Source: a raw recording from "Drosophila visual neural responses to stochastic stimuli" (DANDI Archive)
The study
The authors manipulate ion channel expression in single cell types of the motion-detection circuit in the optic lobe of living Drosophila, and ask how the timing of these inputs relates to the speed tuning of the direction-selective neurons T4 (light edges) and T5 (dark edges).

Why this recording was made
It is one of many, not chosen for what it shows. By its label (T4T5_GC6f_Mi1) it is a genetic control: Mi1 driver, no manipulation; female fly. T4 and T5 are imaged with GCaMP6f (930 nm excitation), brighter when calcium rises. Left panel: fluorescence, fixed contrast. Right panel: dF/F against each pixel's 25th percentile in this clip, -48.3% (black) to +528.9% (white). The clip covers 0 to 59.69 s, raw frames 1-780 of 11199, 4 averaged per frame (about 0.31 s each, assuming 13 Hz; the series header says 3 Hz). Visual stimuli were used, but what was shown when is not stored. No scale; the picture may be rotated or mirrored. Frames appear already motion-corrected, and 28 strongly shifted raw frames were moved back, so black margins and jumps can be artefacts; horizontal stripes or uniform flicker are probably stray stimulus light. No structures are labelled.

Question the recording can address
Does calcium signal in the T4 and T5 neurons change during a visual-stimulus session, and if so where and when?

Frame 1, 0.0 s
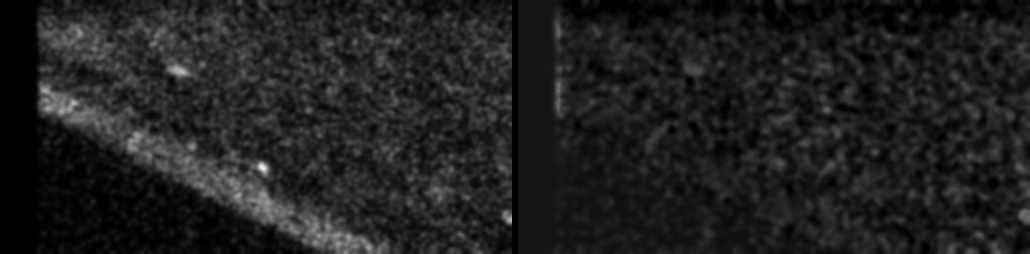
T4 and T5 neurons are the first strongly direction-selective cells in the fly's motion pathway, and in this frame their calcium is close to rest. From other work, T4 dendrites in medulla layer 10 compare light-edge signals from neighbouring columns, with Mi1 providing a major excitatory input, while T5 dendrites in the first lobula layer do the same for dark edges using Tm cells (PMC6338461). Both send axons to the lobula plate, where four layers each collect terminals tuned to one of four directions. Motion in the preferred direction depolarises the cell and opens voltage-gated calcium channels, and GCaMP6f reports the resulting rise. The study asks whether the timing of the inputs sets speed tuning; in this control, Mi1 should be unaltered.

The labelled processes form a dense oblique band at the border of the tissue, beside a broader, dimmer neuropil with a few compact bright spots. The band is probably one layer of T4/T5 arbors, either dendrites such as those of T4 in medulla layer 10 or terminals in the lobula plate; this frame alone does not decide. dF/F is low and grainy throughout, with no patch or layer of coordinated activity; the bright line at the blank margin of the recorded field is probably a motion-correction artefact. The bright spots barely stand out in dF/F, so they probably reflect more indicator or resting calcium rather than a response.

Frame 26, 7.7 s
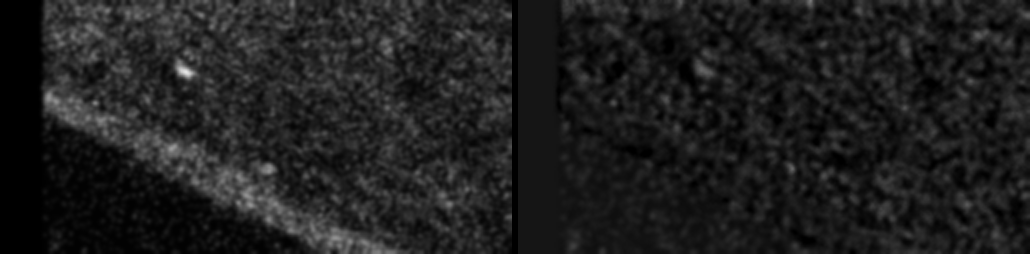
The T4 and T5 neurons stay close to resting calcium through almost all of these eight seconds. The one exception is at the start: labelled tissue brightens by about a tenth at 0.3 s, with a small patch of neuropil at the edge of view, and settles within about two seconds. That may be a brief response to the display coming on, or to the start of scanning. Afterwards neither the border band nor the broader neuropil shows a coordinated dF/F rise, only grain. GCaMP6f typically rises within a few hundred milliseconds and decays over roughly a second or less, so a sustained response to preferred motion should have stood out. Stray display light, measured outside the tissue, stays low and nearly steady, so the cells are probably facing a dark screen with no edge crossing it.

The compact spot beside the band dims over the first few seconds and stays dimmer, while the other spot, deeper in the neuropil, becomes slightly brighter. Opposite slow changes without any response around them fit a slight drift in focal plane better than calcium signalling, though local activity is not excluded. The bright line at the field's margin comes and goes with small shifts, which supports the artefact reading.

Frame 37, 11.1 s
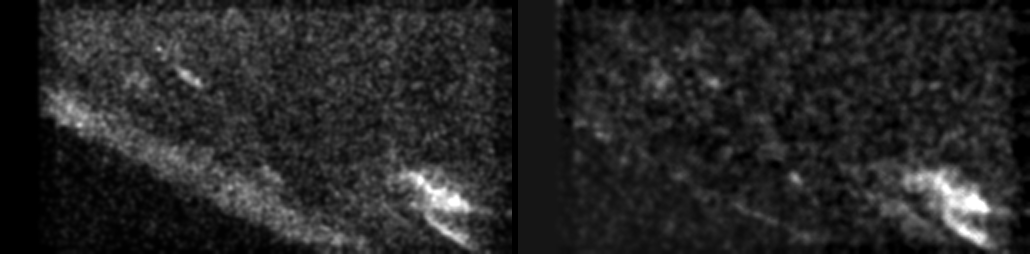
A group of T4/T5 processes in the neuropil, away from the border band, fires its first strong calcium signal, probably as a light edge enters its part of the visual field. Stray display light outside the tissue has been climbing since about 8 s, so the screen is filling with light. A faint patch at 10.5 s becomes a hooked, strongly bright patch at 10.8 s and two oblique strands at 11.1 s, with dF/F rising to about three times rest above baseline where there was only grain before. The band and most of the neuropil do not brighten with it. Because the optic lobe maps visual space, a few neighbouring columns would light up together; the two strands could be separate layers or branches.

The frames also shift sideways here: the compact spot is stretched, the small spot beside the band has faded, and shifted margins appear. A slip could blur landmarks, but it cannot create a patch this bright, and the band and resting anatomy around it can still be recognised. A decay over about a second at this site would strengthen the calcium reading.

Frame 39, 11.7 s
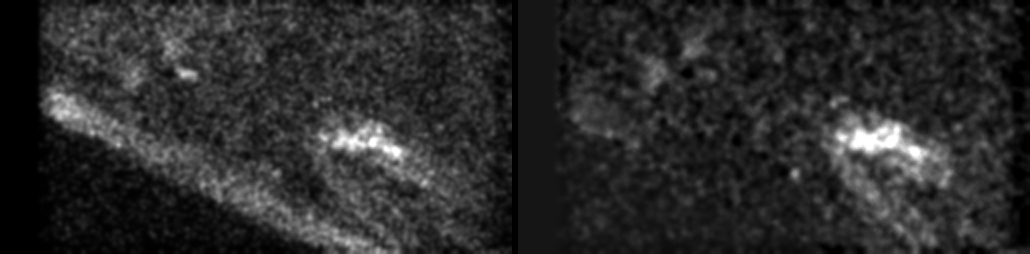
The calcium signal travels through the T4/T5 neuropil. The bright patch occupies a new site at each step, moving along the neuropil and away from where it began. The tissue slips sideways at 11.4 s and is mostly back by 11.7 s, yet the patch keeps advancing in one direction, so sideways motion cannot account for its path. Where the patch began, dF/F falls from about 3 to 0.5 within 0.6 s, with no plateau, as expected of GCaMP6f after a brief burst.

Because neighbouring columns view neighbouring points in space, the likeliest cause is an edge crossing the visual field and exciting T4/T5 cells in turn; stray display light is still rising, which fits a light edge filling the screen. The second strand is now only a faint limb, so it probably belongs to another layer or branch that was driven more weakly or briefly.

The far end of the border band also begins to brighten by 11.7 s, by about half of its resting level. Fine lines that appear near the compact spot at 11.4 s and are gone by 11.7 s coincide with the slip. A tilting plane cutting an active, curved layer could still mimic part of the travel.

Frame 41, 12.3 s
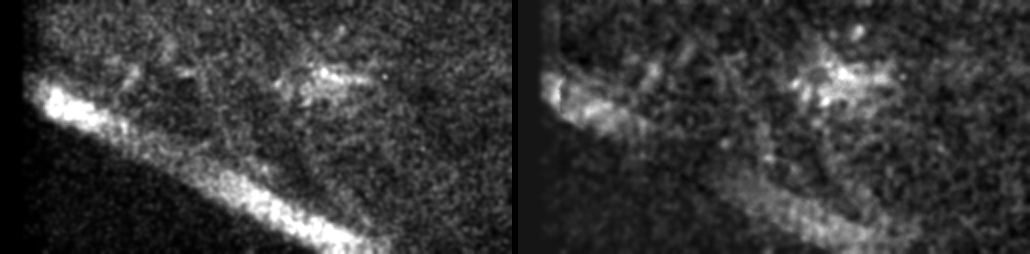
Calcium now rises in two linked places, the travelling patch in the T4/T5 neuropil and the border band, which fits one edge exciting the dendrites and the axon terminals of the same cells. At 12.0 s the patch opens into a loop of fine strands, with a thin process running from it to the active end of the band; by 12.3 s the process has dimmed and the patch lies further inward. The process lies where a faint neurite is already present at rest, so an axon filling with calcium explains it better than new anatomy entering focus. The landmarks hold their places and the resting anatomy around the band is as recognisable as in quiet periods.

The border band brightens strongly, first at its two ends and then along most of its length, roughly doubling its fluorescence. Its hot stretch lies where the neurite joins it, as expected if the band holds T4 dendrites in medulla layer 10 and the neurites are T4 axons on their way to the lobula plate; this identification is probable, not shown. Stray display light is still rising, so a light edge, the effective stimulus for T4, is probably crossing the eye's view.

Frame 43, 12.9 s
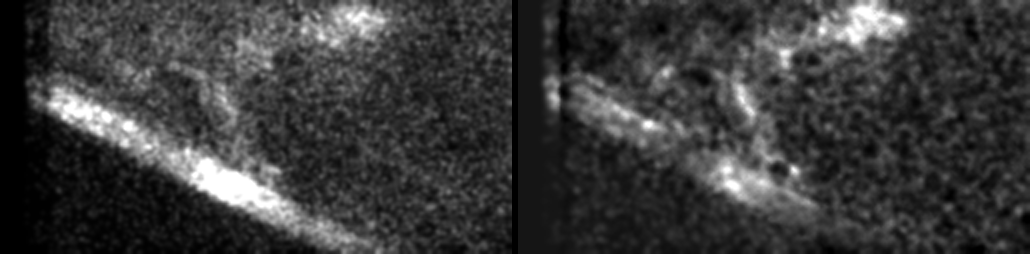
The calcium response sweeps on through the T4/T5 cells, and the border band reaches its strongest signal of this episode. Two active stretches of the band, one from each end, move toward its middle, and the brightest point rises to about three times resting fluorescence by 12.9 s. Meanwhile the patch in the neuropil moves further from the band and stays strong, because new terminals light up as earlier ones fade. Movement of both along their layers in the same direction of the map is what successive columns should do as an edge passes.

At 12.6 s a thin, straight process with a swollen far end joins the band at the moving hot stretch, and by 12.9 s neighbouring pieces have taken over. A faint neurite runs near this place at rest, so probably different axons of one bundle carry the signal in turn. The dark gap beside the band at 12.9 s is probably where the displaced bead normally sits, since the frame is shifted slightly sideways. The resting anatomy can still be matched, so a large change in depth is unlikely, though a small one could alter which strands are sharp.

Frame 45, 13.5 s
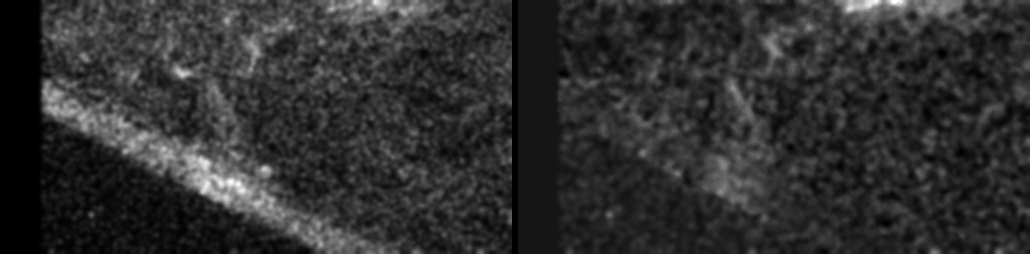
Calcium is decaying in the border band as the sweep leaves this part of the T4/T5 map. The band's middle segment holds its peak at 12.9 to 13.2 s and then falls by more than a third in 0.3 s, while both ends, which were active earlier, have already dropped further. That order, with the last stretch to light up being the last to fade, fits GCaMP6f decay after an edge has passed. The compact spot and the small spot beside the band are distinct, and the frame matches the resting anatomy as well as quiet frames do, so refocusing is not needed to explain the fall.

The neurites near the junction fade with the band: a bright bead on the inner strand at 13.2 s becomes a dim, forked process by 13.5 s. They are probably the axons of the columns that have just been active. The strongly bright patch has reached the edge of view, still near the top of the dF/F scale, so the wave is leaving the field and its last part cannot be followed. Stray display light has nearly levelled off, as if the light edge had almost filled the screen.

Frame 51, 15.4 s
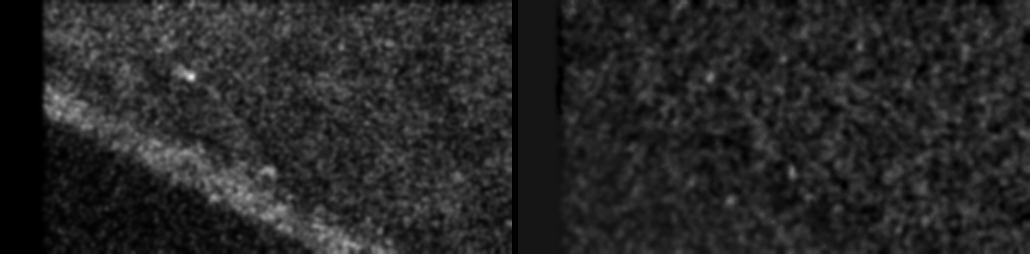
The T4/T5 neurons return to near-resting calcium as the first sweep ends. The strong patch in the neuropil is almost gone by 13.8 s, leaving only a trace at the edge of view; the wave had reached that edge, so its last terminals lie outside the field.

The border band recovers over about a second. Its middle segment falls from roughly 1.3 times baseline above rest at 13.5 s to 0.5 at 14.2 s and 0.3 at 14.8 s, a smooth tail with a time constant near half a second, as expected for GCaMP6f. The compact spot and the small spot beside the band hold their places, and the tissue hardly shifts, so this decay is the clearest calcium evidence in the episode. The neurite running toward the band fades alongside it.

Stray display light stays high after the sweep, which lifts fluorescence slightly everywhere, including outside the tissue. The screen therefore probably remains bright, and the cells fall silent anyway, as T4 should once the light edge has passed and nothing is moving.

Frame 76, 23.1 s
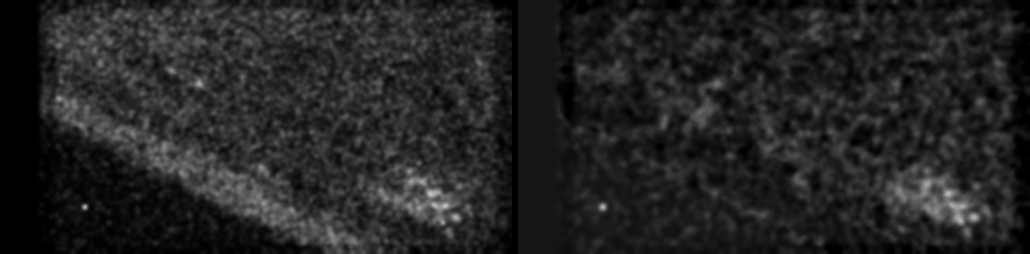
The T4/T5 neurons stay near resting calcium for about seven seconds while the screen is bright, and then a second response begins as the screen darkens. Until about 22 s the border band and the two landmark spots persist, and dF/F shows only grain, apart from a thin line along the band's edge around 16.6 s that a small sideways slip would explain. Stray display light outside the tissue holds steady until about 20 s and then starts to fall.

A short streak appears at 22.8 s, and by 23.1 s a cluster of bright puncta lies in the neuropil, at the place where the first sweep started. These are probably axon terminals of a few neighbouring columns. A darkening edge should drive T5 rather than T4, and the border band stays silent, as expected if it holds T4 dendrites. The frame is smeared and displaced at 23.1 s, with the compact spot moved and faded, so fine shapes in it should not be trusted. However, another control fly responds at the same time and its stray light falls together, so a shared stimulus explains the onset better than this fly's own movement.

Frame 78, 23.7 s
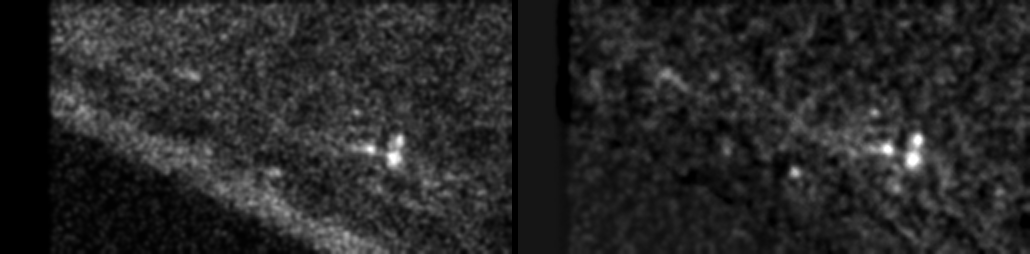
The second response moves along the T4/T5 neuropil by the same route as the first. The cluster of puncta dims into broken strands at 23.4 s, and at 23.7 s three compact varicosities further along carry the strongest signal, near the top of the dF/F scale. Two of them lie almost where a short process and a small blob were visible at 23.4 s. They are probably terminals of the columns now under the edge, and the rise is fast enough for GCaMP6f.

The tissue is displaced sideways through these frames, so the spot beside the band appears shifted, with a dark neighbour in dF/F, and its apparent rise is mostly displacement. The resting anatomy is hard to match at 23.4 s but fits normally again at 23.7 s, so the three varicosities are not simply a blurred frame.

Stray display light is still falling, which fits a dark edge and therefore T5 cells. The border band does not brighten, in contrast to its strong signal when the screen was filling with light. A band of T4 dendrites would behave this way, since T4 favours light edges.

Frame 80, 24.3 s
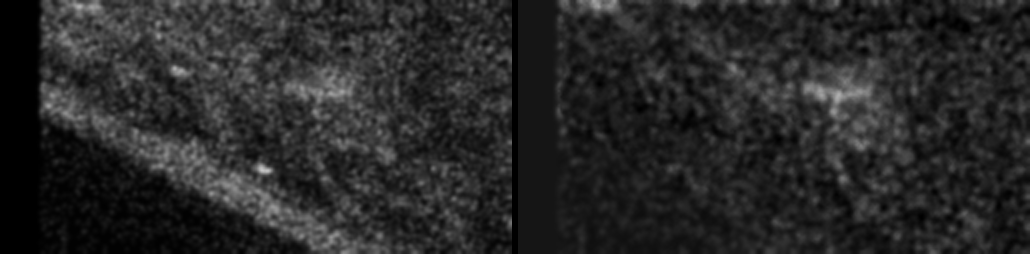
The calcium wave keeps moving along the T4/T5 neuropil, and the three varicosities fade behind it. The stretch that held them falls by about half at each 0.3 s step, a rate similar to the decay behind the first sweep and compatible with GCaMP6f after a brief burst. At 24.0 s a diffuse patch has taken over further along, with only a dim, short bar near two of the beads.

By 24.3 s the patch is a fainter, branched arbor further along the same route. The frame has slid back by then, so part of the jump is displacement, but the arbor's net advance is much larger than that of either landmark spot. The spot beside the band flashes in dF/F at 24.0 s and shows no rise once it slides back, so that flash mainly reflects displacement.

The border band stays quiet while stray display light falls, so this looks like a dark edge driving T5 terminals without engaging T4 dendrites. The signal is weaker than in the first sweep, perhaps because fewer labelled cells in this plane prefer the dark edge.

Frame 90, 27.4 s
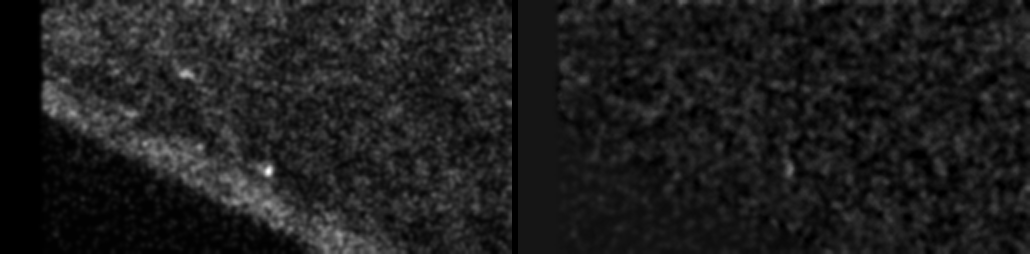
The second sweep crosses the rest of the T4/T5 neuropil and leaves the field, and the neurons return to rest by about 26 s. The branched arbor brightens once more at 24.6 s, then the patch moves on and reaches the edge of view by 25.5 s, roughly 2.7 s after it began. A separate bright streak with a thin process and a rounded swelling also appears at the edge at 24.9 to 25.2 s; it is probably another strand of active cells. By 25.8 s both are gone, partly because the wave has left the field. The tissue is steady throughout, so a depth change is not needed.

The band's middle segment shows a modest rise, about half of its resting level, at 24.6 to 24.9 s, while the rest of the band is silent. Either a few cells there respond to this stimulus or active neurites cross the band at that point. Stray display light reaches its low level at about 25 to 27 s, so the screen has probably gone dark. From 26.5 s dF/F is essentially grain; the mark at the spot beside the band at 27.4 s probably reflects a slight slip or sharper focus.

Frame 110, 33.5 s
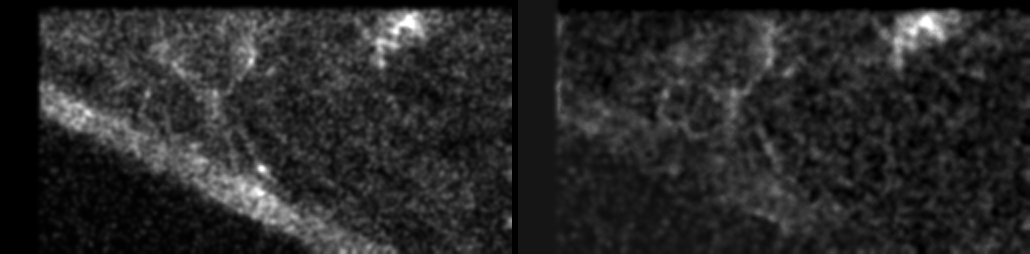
The T4/T5 neurons stay near resting calcium on a dark screen until about 32.6 s, and then a third response begins as stray display light starts to climb again. The lone dF/F flash at the spot beside the band at 31.4 s reflects a sideways slip of the frame.

A strong patch appears at the edge of view at 33.2 s, at the side of the field where the earlier waves left. By 33.5 s two limbs meet at a junction, and thin processes run from it to the border band. These neurites lie where faint ones are present at rest, and the tissue does not shift measurably, so they are probably axons filling with calcium rather than new anatomy in focus.

The band brightens by about 40% on average, most strongly near where the processes meet it. Light edges therefore seem to engage the band and dark edges hardly do, which favours T4 dendrites in medulla layer 10. Another control fly responds in the same seconds. That favours a repeated visual stimulus over a rhythmic body movement as the cause of these episodes, which begin about 11 s apart.

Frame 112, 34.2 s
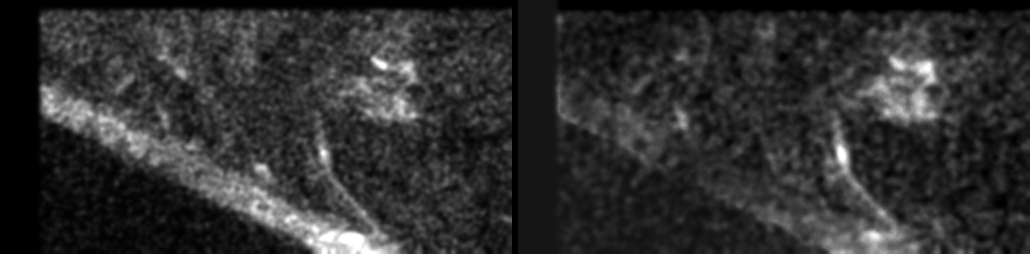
The third calcium wave travels through the T4/T5 neuropil in the opposite direction to the first two. The patch enters from the edge of view and approaches the border band, opening into a lobed arbor by 34.2 s. It does not retrace the earlier route: it runs along a neighbouring, parallel strip of neuropil. From other work, each lobula-plate layer collects terminals tuned to one direction (PMC5582866), so an edge moving the opposite way should light a different layer in reversed order. That is probably what this shows.

The band responds strongly again, and its active stretches now spread from the middle toward its ends, the reverse of their movement in the first sweep. A strand ending at the bead is active at 33.8 s, and by 34.2 s a long, curved neurite with a bright swelling joins the band at the new hot stretch. These are probably T4 axons of successive columns. The bead stays in place and the resting anatomy matches at least as well as in quiet frames, so a change in depth is not needed. Rising stray display light indicates a light edge.

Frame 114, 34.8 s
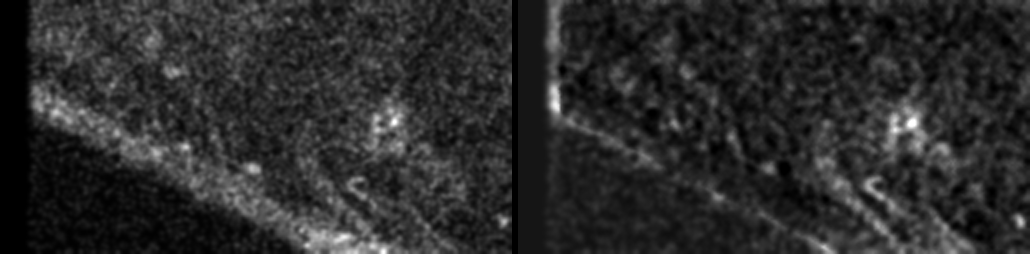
The third wave nears the end of the border band, and several T4/T5 axons carry calcium at once. By 34.8 s roughly parallel strands and a small hooked neurite run toward the band. Strands are already faintly present here at rest, so these are probably fibres of neighbouring columns lit in series. The swelling on the curved process loses about half of its signal in 0.3 s and most of it by 34.8 s, comparable to the decay elsewhere in these sweeps.

The lobed arbor condenses into a compact, near-maximal cluster at 34.5 s, then thins to a few beads as the active zone moves closer to the band. Such changes of outline are expected when different terminals are active in turn.

The frames jump sideways at 34.5 and 34.8 s, but the blank margin moves with the tissue, so most of this jump was probably added by motion correction and not by the brain. The thin dF/F line along the band comes from that jump. Most of the band has decayed, yet its end next to the strands is still at about twice its resting level, so the band's activity is leaving along its length.

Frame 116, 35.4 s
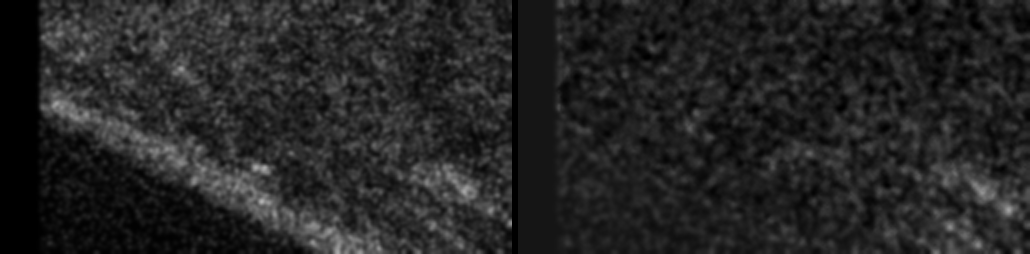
The third wave completes its course through the T4/T5 neuropil and is fading. The beaded cluster has moved on by 35.1 s to a spindle-shaped patch with a short, straight process beside it, further along the border band and nearer to it. This is close to where the first two waves started, so the patch has crossed the field in the opposite order, in a little over two seconds.

By 35.4 s the straight process is almost gone and the patch is a weak, ragged trace in nearly the same place relative to the band. That partial fall at a fixed site, with the sideways jump already reversed, fits GCaMP6f decay in a group of terminals at the end of their response.

The bead beside the band persists and the compact spot is faintly distinct. The border band is back near rest, apart from a small remnant at the end that was active last. Stray display light is still rising slowly, so the light edge has probably passed these columns' receptive fields while it goes on filling the rest of the screen.

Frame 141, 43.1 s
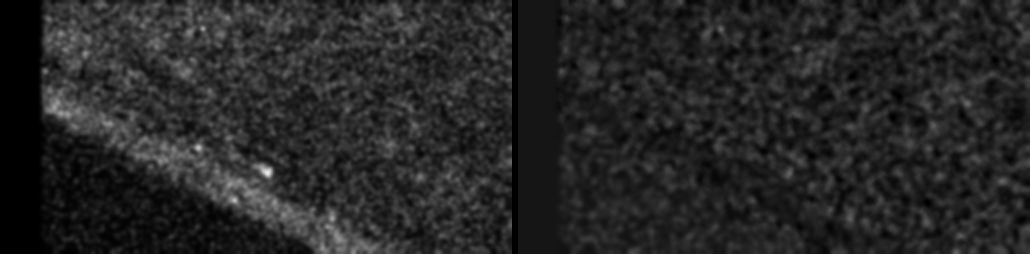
The T4/T5 terminals lit by the third wave fade to rest by about 36.5 s, but a smaller calcium rise follows in a different group of cells. From about 36.9 to 38.5 s the middle stretch of the border band brightens by more than half of its resting level, together with thin neurites that run from it past the compact spot to the edge of view. The rise lasts about two seconds at a fixed place, and the tissue shifts only slightly, so neither slip nor focus explains it well. Another control fly shows a second, smaller peak in the same seconds, which points to the stimulus. These may be T4 cells whose receptive fields the light edge reaches last, since stray display light levels off at about this time.

By 39.4 s dF/F is back to grain, and no layer or patch of columns responds up to 43.1 s although the screen stays bright. Steady light without motion therefore leaves these cells quiet, as expected of T4 and T5. The bead and a smaller punctum along the band are sharp in fluorescence at 43.1 s with little dF/F, probably reflecting dense indicator in good focus rather than activity.

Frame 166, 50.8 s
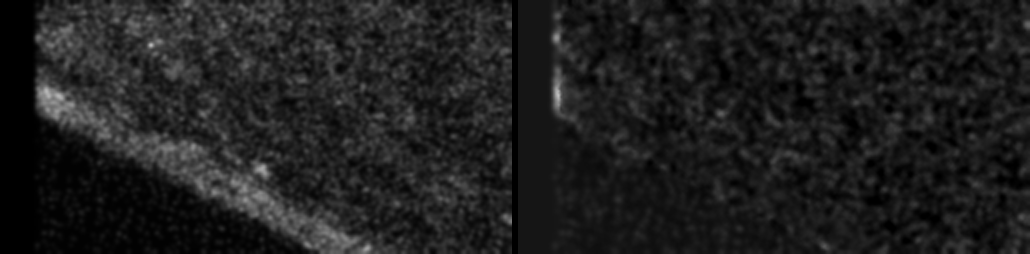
The T4/T5 neurons give a fourth calcium wave, weaker than the third, as the screen darkens. Stray display light starts to fall at about 45 s, so a dark edge is probably crossing, which should drive T5. A lobed patch brightens at the edge of view at 45.2 to 45.5 s and moves toward the border band along the same strip as the third wave and in the same direction: it forms a forked, oblique strand by 46.8 s and reaches the far end of its path by 47.4 s. A light edge and a dark edge moving the same way would end in the same lobula-plate layer, through T4 and T5 respectively, and that is probably why the two waves share one strip.

The tissue slips slightly sideways at 46.8 and 47.1 s, far less than the patch travels. The band stays mostly silent, apart from a short middle stretch that brightens by about half at 46.2 to 47.1 s. This repeats its difference between light and dark edges. By 48.3 s the neurons are back near rest, on a screen that is almost dark again. The bead's dF/F flash at 49.5 s has no partner in its surroundings and probably reflects slip or focus.

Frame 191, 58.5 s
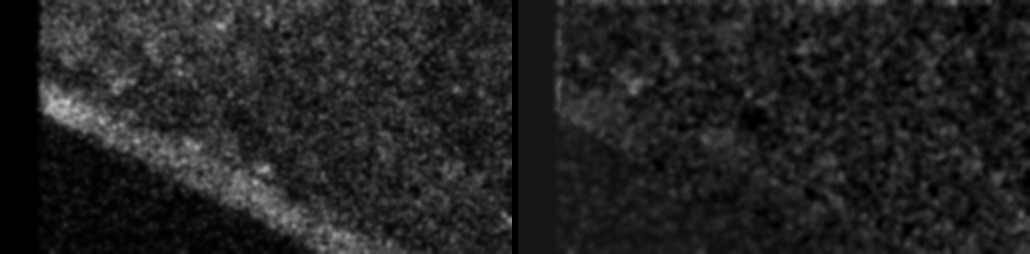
The T4/T5 neurons stay near resting calcium on a dark screen until about 57 s, and by 58.2 to 58.5 s a fifth response seems to begin. Until then dF/F is essentially grain, while the bead and a second punctum beside the border band, sharp from about 52 to 56 s, show no matching rise and so probably mark dense indicator in good focus.

Stray display light starts to climb again at about 57 s, as it did before the first and third waves, so another light edge is probably entering. At 57.8 s a few faint strands brighten in the neuropil. By 58.2 s one end of the band rises by about half of its resting level and keeps that level, joined at 58.5 s by a small ragged patch in the neuropil nearby and a spot beside the band's middle. The tissue has not shifted and the resting anatomy matches as well as it did in quiet frames, so calcium entry is the better explanation. The same end of the band was also the first to brighten in the first wave. The onset comes about 13 s after the fourth, close to the earlier spacing of 10 to 12 s, which fits a repeating visual stimulus.

